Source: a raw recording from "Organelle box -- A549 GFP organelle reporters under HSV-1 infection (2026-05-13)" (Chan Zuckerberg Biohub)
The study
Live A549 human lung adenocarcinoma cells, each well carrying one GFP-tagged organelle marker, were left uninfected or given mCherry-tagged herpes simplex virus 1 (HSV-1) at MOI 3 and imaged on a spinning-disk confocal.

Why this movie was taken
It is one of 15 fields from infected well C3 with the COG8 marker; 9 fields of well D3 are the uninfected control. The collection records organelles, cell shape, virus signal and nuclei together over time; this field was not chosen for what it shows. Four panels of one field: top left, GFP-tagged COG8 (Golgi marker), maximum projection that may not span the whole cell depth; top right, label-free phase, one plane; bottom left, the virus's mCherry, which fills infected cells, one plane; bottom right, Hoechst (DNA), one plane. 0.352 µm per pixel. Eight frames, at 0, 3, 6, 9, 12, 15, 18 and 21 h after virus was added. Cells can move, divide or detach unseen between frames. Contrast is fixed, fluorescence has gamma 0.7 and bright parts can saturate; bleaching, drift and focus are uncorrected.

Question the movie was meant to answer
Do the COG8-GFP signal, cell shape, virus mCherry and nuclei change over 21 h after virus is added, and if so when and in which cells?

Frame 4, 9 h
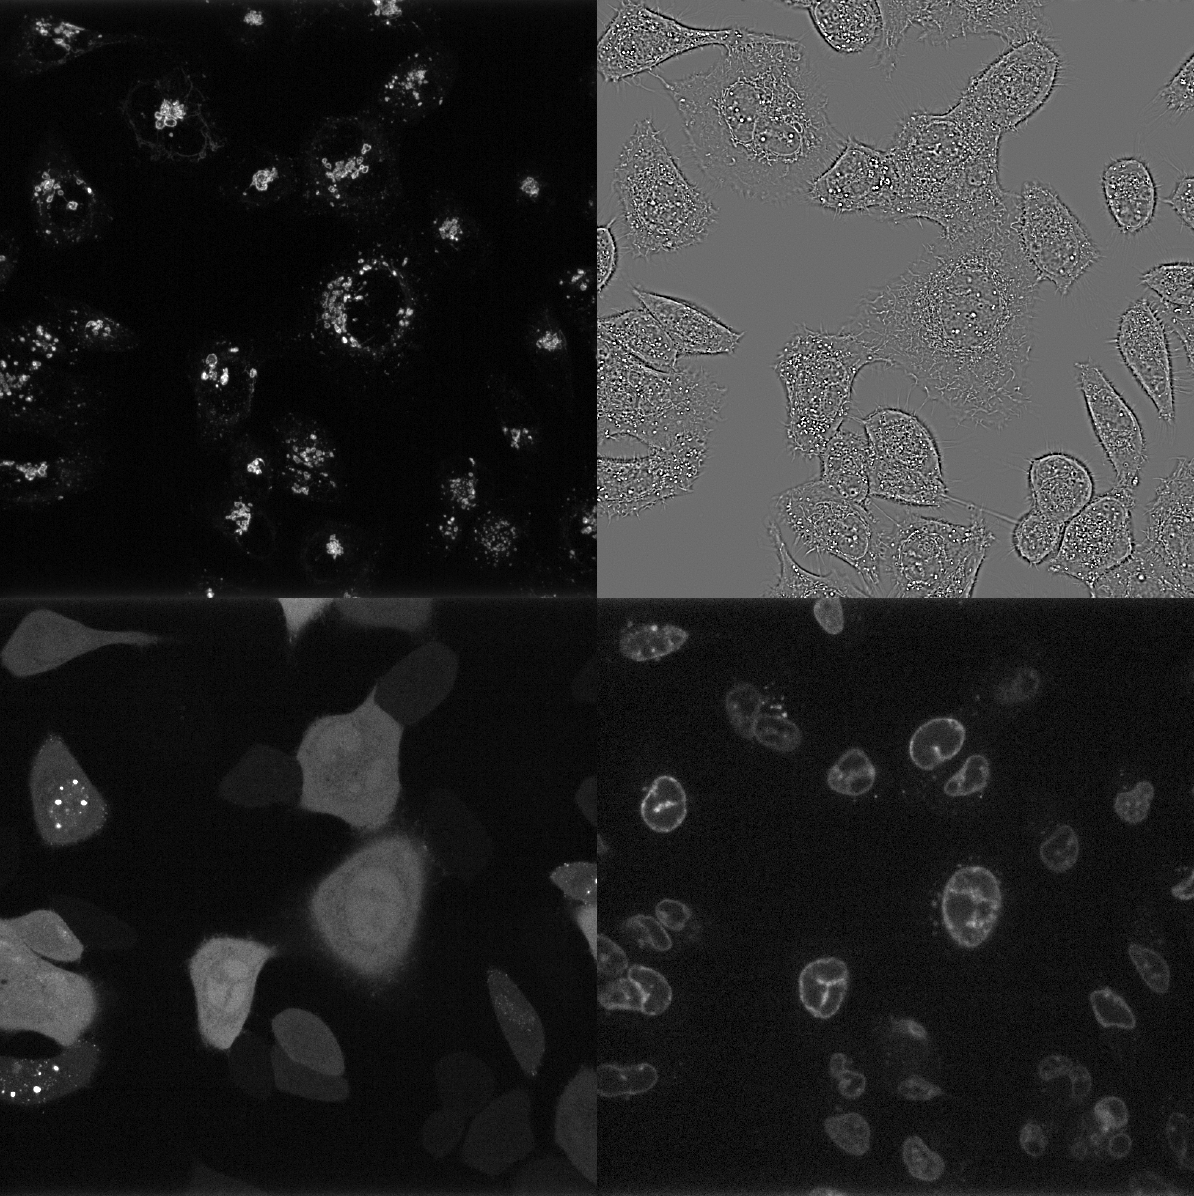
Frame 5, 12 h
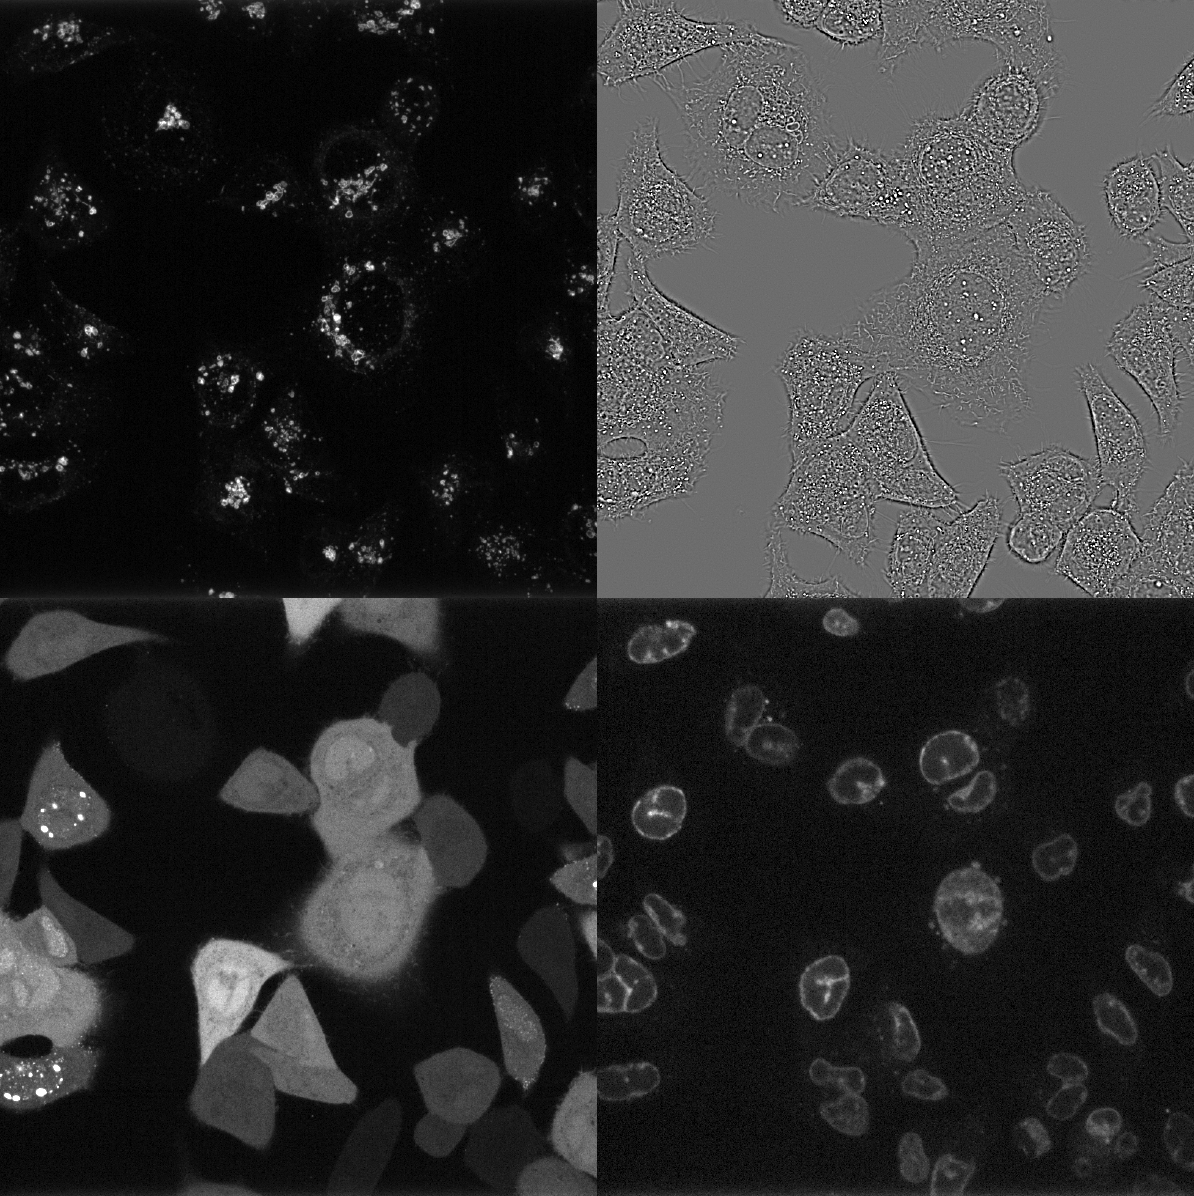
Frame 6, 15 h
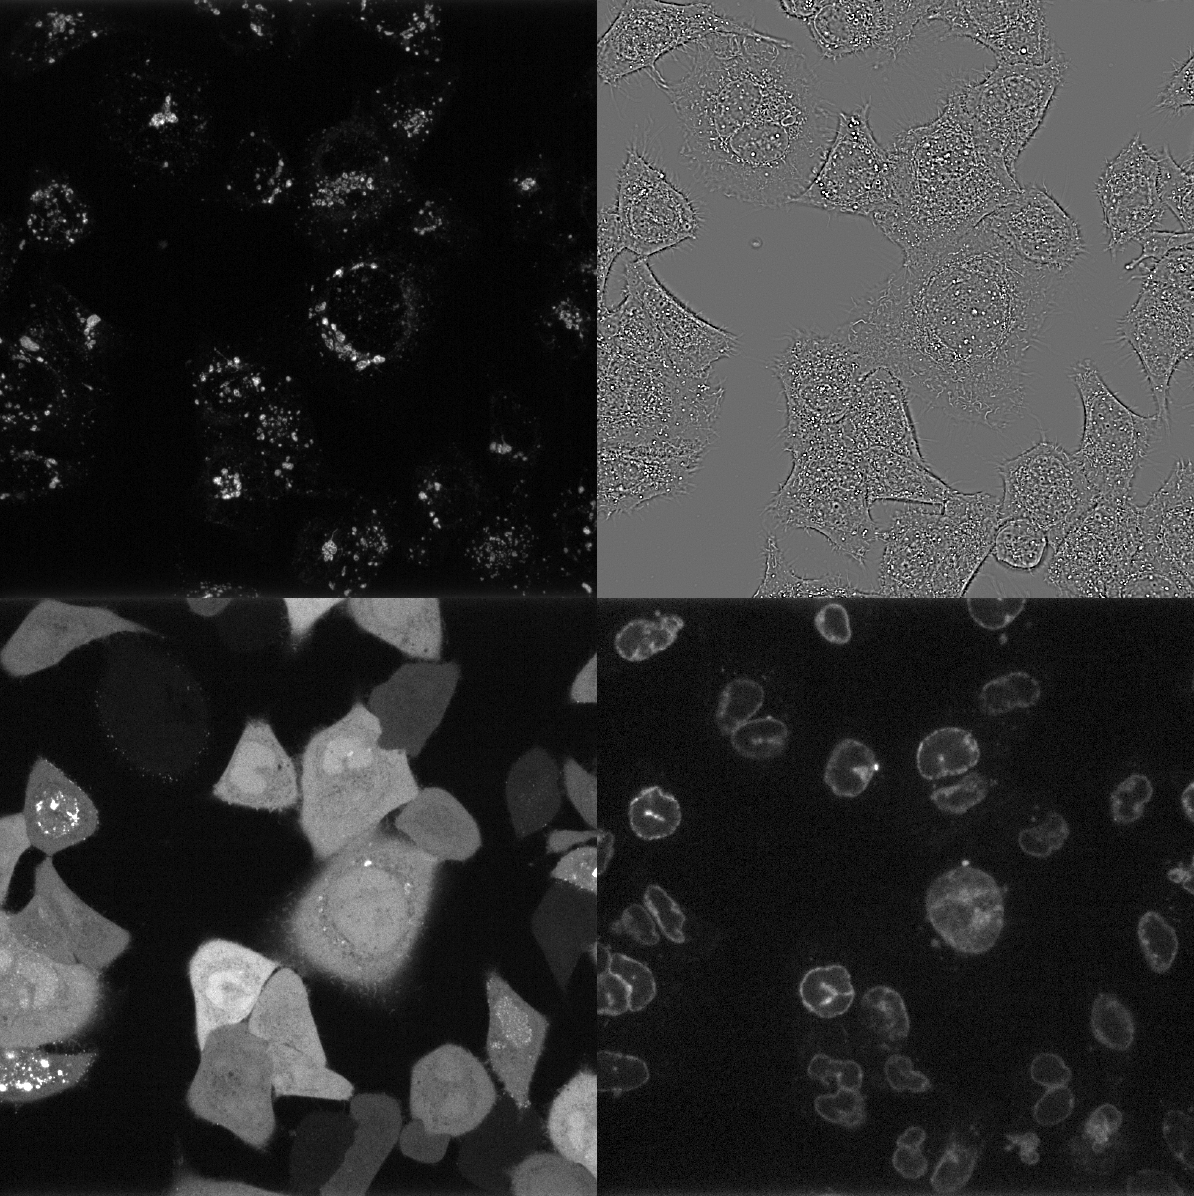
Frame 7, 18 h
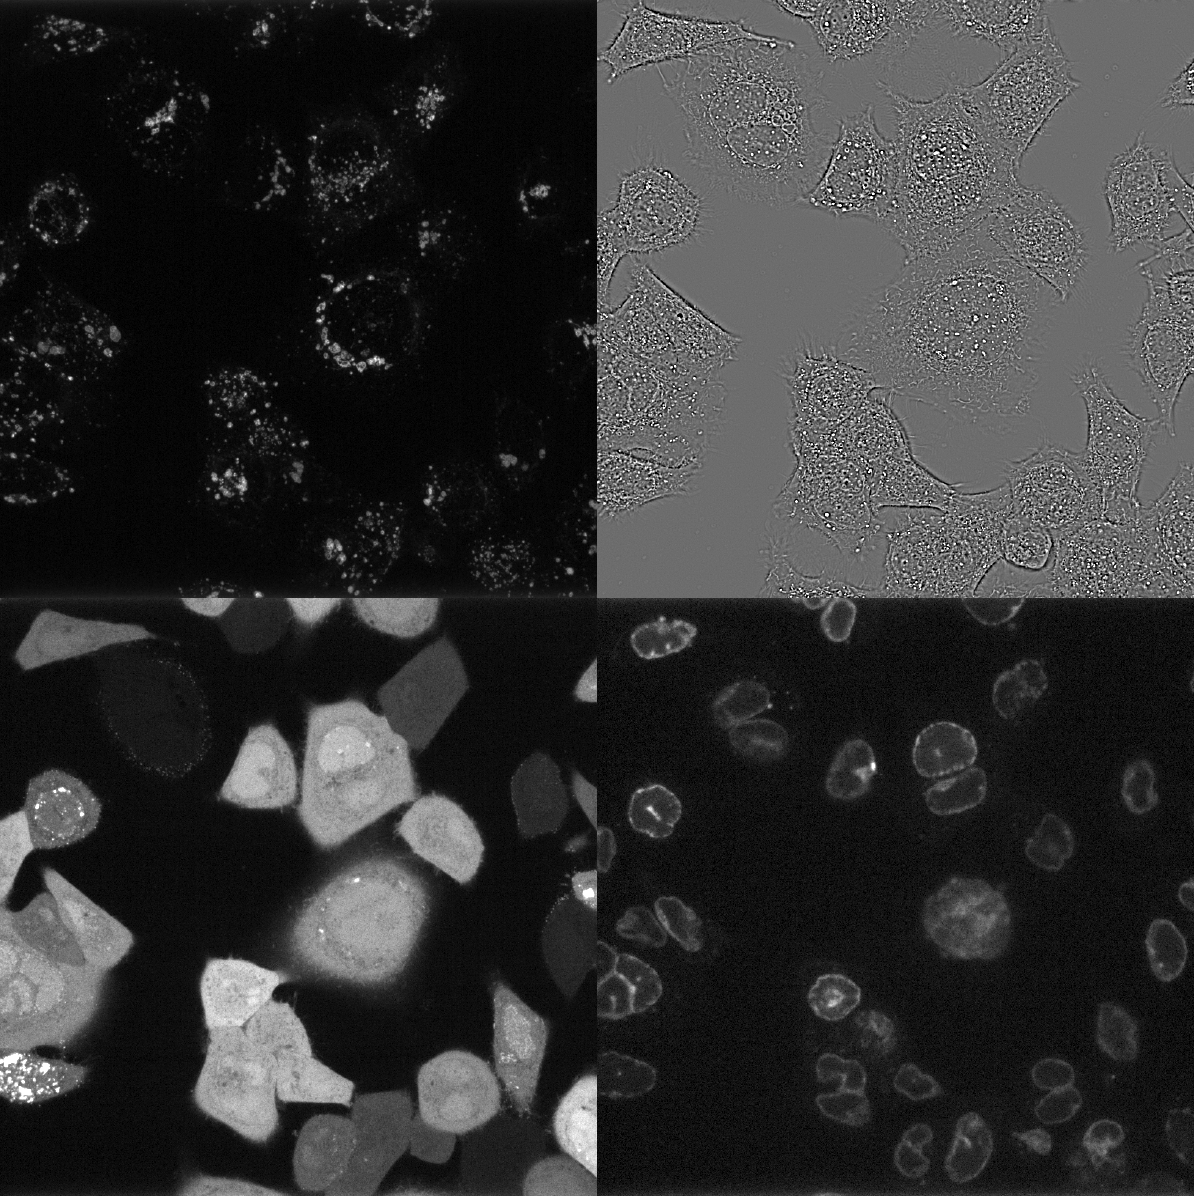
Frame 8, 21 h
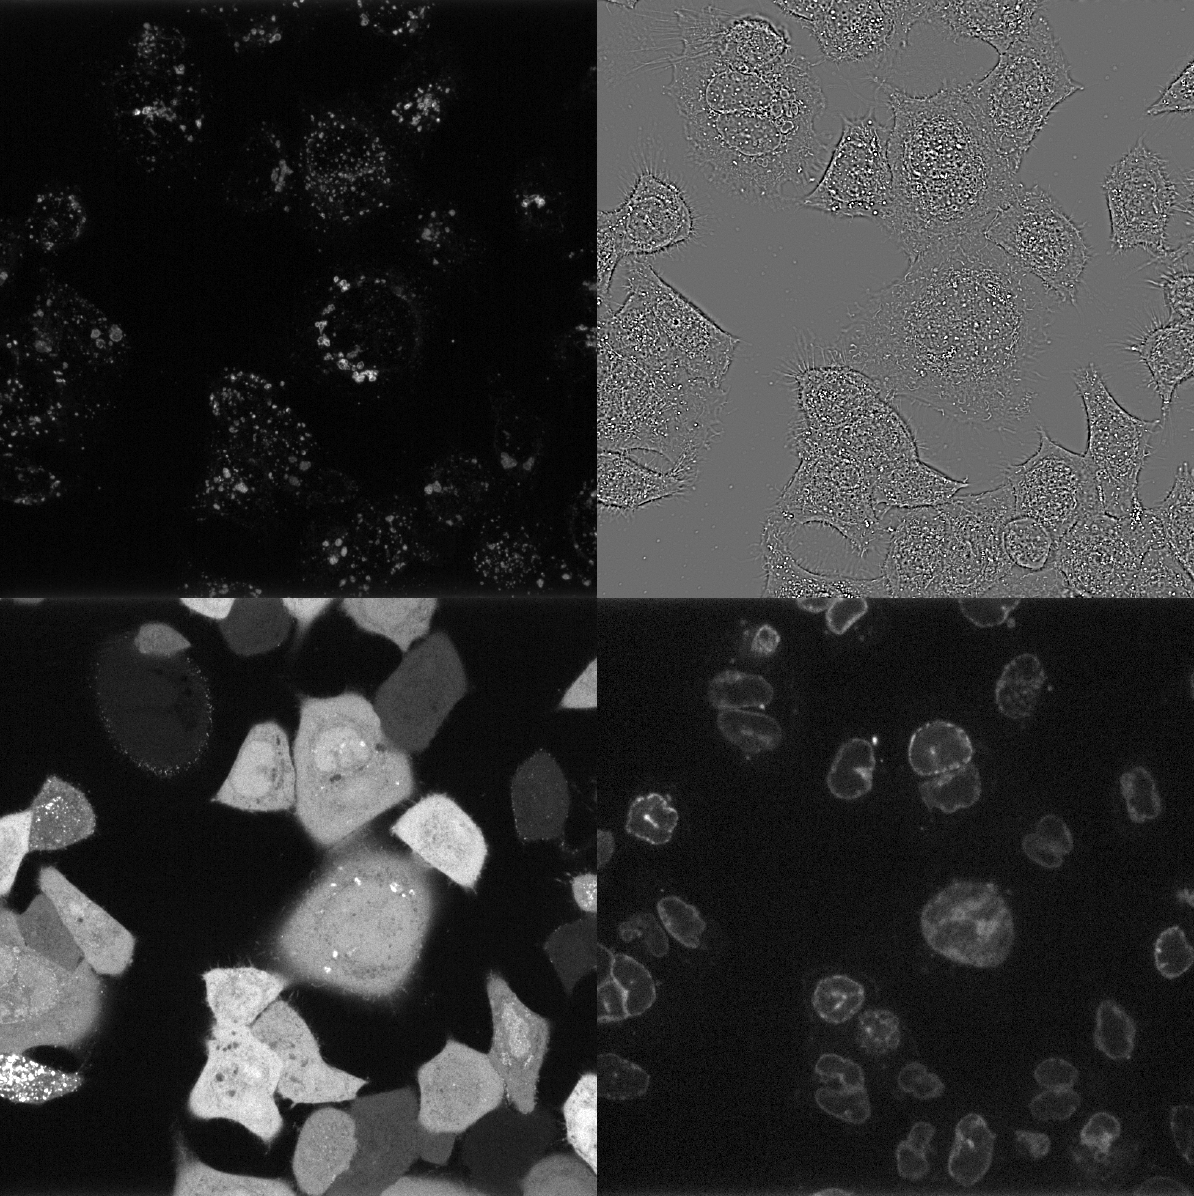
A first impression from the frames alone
A cell with early, complete Golgi dispersal stays a low mCherry expresser throughout. Seen: its compact COG8 is already in pieces at 9 h, when mCherry is barely detectable. It rounds at 12 h, re-spreads at 15 h with the Golgi still in pieces, and its mCherry remains dim to 21 h despite a bright neighbour. The two-nucleus cell, far brighter, keeps its COG8 pieces on one side until 15 h. Inference: Golgi breakdown may depend on an early viral or host step rather than on the amount of late product, or this cell has a partly blocked infection that still delivers the Golgi effect. Prior Golgi disassembly around mitosis is an alternative, but it would be expected to reverse within hours.

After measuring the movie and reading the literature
A dim infected cell's Golgi breaks up normally
One herpes-infected cell that stayed dim in the virus's red signal did lose its compact Golgi, but within the same three hours as the red signal appeared, most widely while the cell was rounded, with the pieces later gathering again on one side, much as in other cells at the same stage.

What could not be tested comes first: no stage marker, microtubule label, inhibitor or frames closer than 3 h exist here, and the record does not say what drives the mCherry. Whether an early step causes Golgi breakup is therefore open.

The first reader picked one cell at the top of the central island whose Golgi breaks up although its mCherry stays dim. The cell is real and followable, with no mitotic figure or daughter in 8 of 8 frames. COG8 is compact to 6 h, in 8 pieces at 9 h and 16 at 12 h; mCherry appears in the same 6-9 h step and plateaus at 0.13 of full scale.

Three parts do not hold. At 9 h its mCherry is median for its field. The scatter is not complete and lasting: polarity about the nucleus drops to 0.36 at 12 h, when the cell is round, and returns to about 0.8 by 15-21 h, so projection of a rounded cell plausibly adds to the peak, though pieces exist before and after. And spread is ordinary for its mCherry: 74th, 79th, 63rd, 23rd, 53rd percentile of matched cells. Against my reading, its largest piece at 12 h is the smallest share of 19 matched cells. Against the reader's, its RMS never leaves the uninfected range.

Spread rises with mCherry in 4 of 4 infected fields at 9 and 12 h; the link is gone by 18-21 h. In 58 tracks, spread at 9 h goes with mCherry at 9 h more than with the final level (difference in rho 0.38, 95% 0.20-0.58). This fits staggered onset in one well. Two of 2 uninfected fields show no rise.

Eleven of 58 tracks keep a low plateau; 9 of 11 end with Golgi coverage below the uninfected 5% cut, against 41 of 47 bright ones, but the target is not among the 9, and 0 of 11 pass the RMS cut. Low tracks trend less spread throughout (p 0.07-0.16). A bright reporter is not needed for breakup; whether its level matters to final extent is undecided (difference 1.3 µm, -1.8 to 3.4). The bright neighbour seems to come from two cells (fusion or overlap is inference), so it is a poor comparator.

Nearest print: PMC7948757 already stages Golgi fragmentation in single HSV-1 cells with wide asynchrony at MOI 3; PMC9262197 repeats it in U2OS; PMC6570482 covers low expressers; PMC2882321 offers an early mechanism, untested here. What remains is one live cell's time course. Verdict: real, mostly ordinary; special interpretation not supported.

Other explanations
1. An early viral or host step, independent of late product amount, breaks the Golgi (about 15% as something this cell shows). For: 9 of 11 low-plateau tracks end with low coverage; in 17 new-onset tracks, spread does not rise with the eventual plateau (rho -0.15 at 9 h, p=0.56; -0.29 at 12 h, p=0.26). Against: none of these readouts separates an early step from a modest amount of any later one; the reporter's class is unknown; low tracks trend less dispersed at 0, 3, 6 and 9 h after onset (4.0 v 4.9, 4.4 v 6.0, 5.9 v 7.5, 6.0 v 8.5 µm; p 0.07-0.16).
2. Partly blocked infection (about 20%, not exclusive with the main explanation). For: low plateau. Against: marginated chromatin. A weak reporter looks the same. Untested.
3. Mitosis between 6 and 12 h (<3%): one nucleus throughout, still in pieces at 21 h.
4. Projection, focus or rounding makes all of it (about 5%): separate rings persist when spread. Projection plausibly contributes at 12 h.
5. Identity swap (<5%): nucleus continuous, but 6-9 h is one 3 h step.

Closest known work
NEAREST: PMC7948757 (opened; passages): dual-reporter HSV-1, HFF, MOI 3. Golgi compacts in stages 1-3 and fragments in stage 4 in all 12 imaged cells; stage varies greatly between cells at one time; cells round late. Same: fragmentation, asynchrony, rounding. Differs: Golgi in fixed cells, staged by ICP0/gC. Left as new: only that one A549 cell was followed live with COG8, with a dim plateau and pieces that re-gather.
PMC9262197 (opened; passages): U2OS, GM130 and TGN46 disperse in high-gC cells; fixed.
PMC2882321 (opened; passages): ICP0 necessary and sufficient to dismantle microtubules; its move to the cytoplasm occurs with acyclovir. A possible early mechanism; Golgi dispersal not reported in the passages read.
PMC5572415 (opened; passages): Golgi fragmentation in infected neurons through Src/Dyn2; cites Campadelli 1993 (not opened).
PMC6570482 (opened; passages) and PMC12153267 (opened; passages): single-cell heterogeneity, low expressers, late-protein threshold for progeny; no Golgi-against-expression result in the passages read.
PMC10374626 (not opened; found).

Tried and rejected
Rejected: mitosis, identity swap, mCherry saturation, repeated frames (differences 14-16 grey levels). Bleaching: GFP p99 falls 186 to 80 in this field while controls stay about 132-171, so not simply bleaching; thresholds were set relative to each cell's own peak. Came out against me or limited: RMS cannot separate this cell from uninfected cells with long ribbons; piece count and largest-piece share change with threshold and are exactly where the cell looks extreme; 9 of 58 tracks touch a field edge at some time (without them the 9 h correlations are 0.67 with 9 h mCherry and 0.30 with plateau). Masks of very dim cells are nucleus-seeded and expanded 25 px, so may clip or mix neighbours, and two-nucleus cells are split. Control and infected wells also differ in confluence. Positive check: the measure follows the neighbour's visible late dispersal (5.5 to 11.6 µm). Maximum projection, which may not span the cell, could add scatter at 12 h; mCherry and Hoechst are single planes, so brightness and nuclear area can vary with focus.

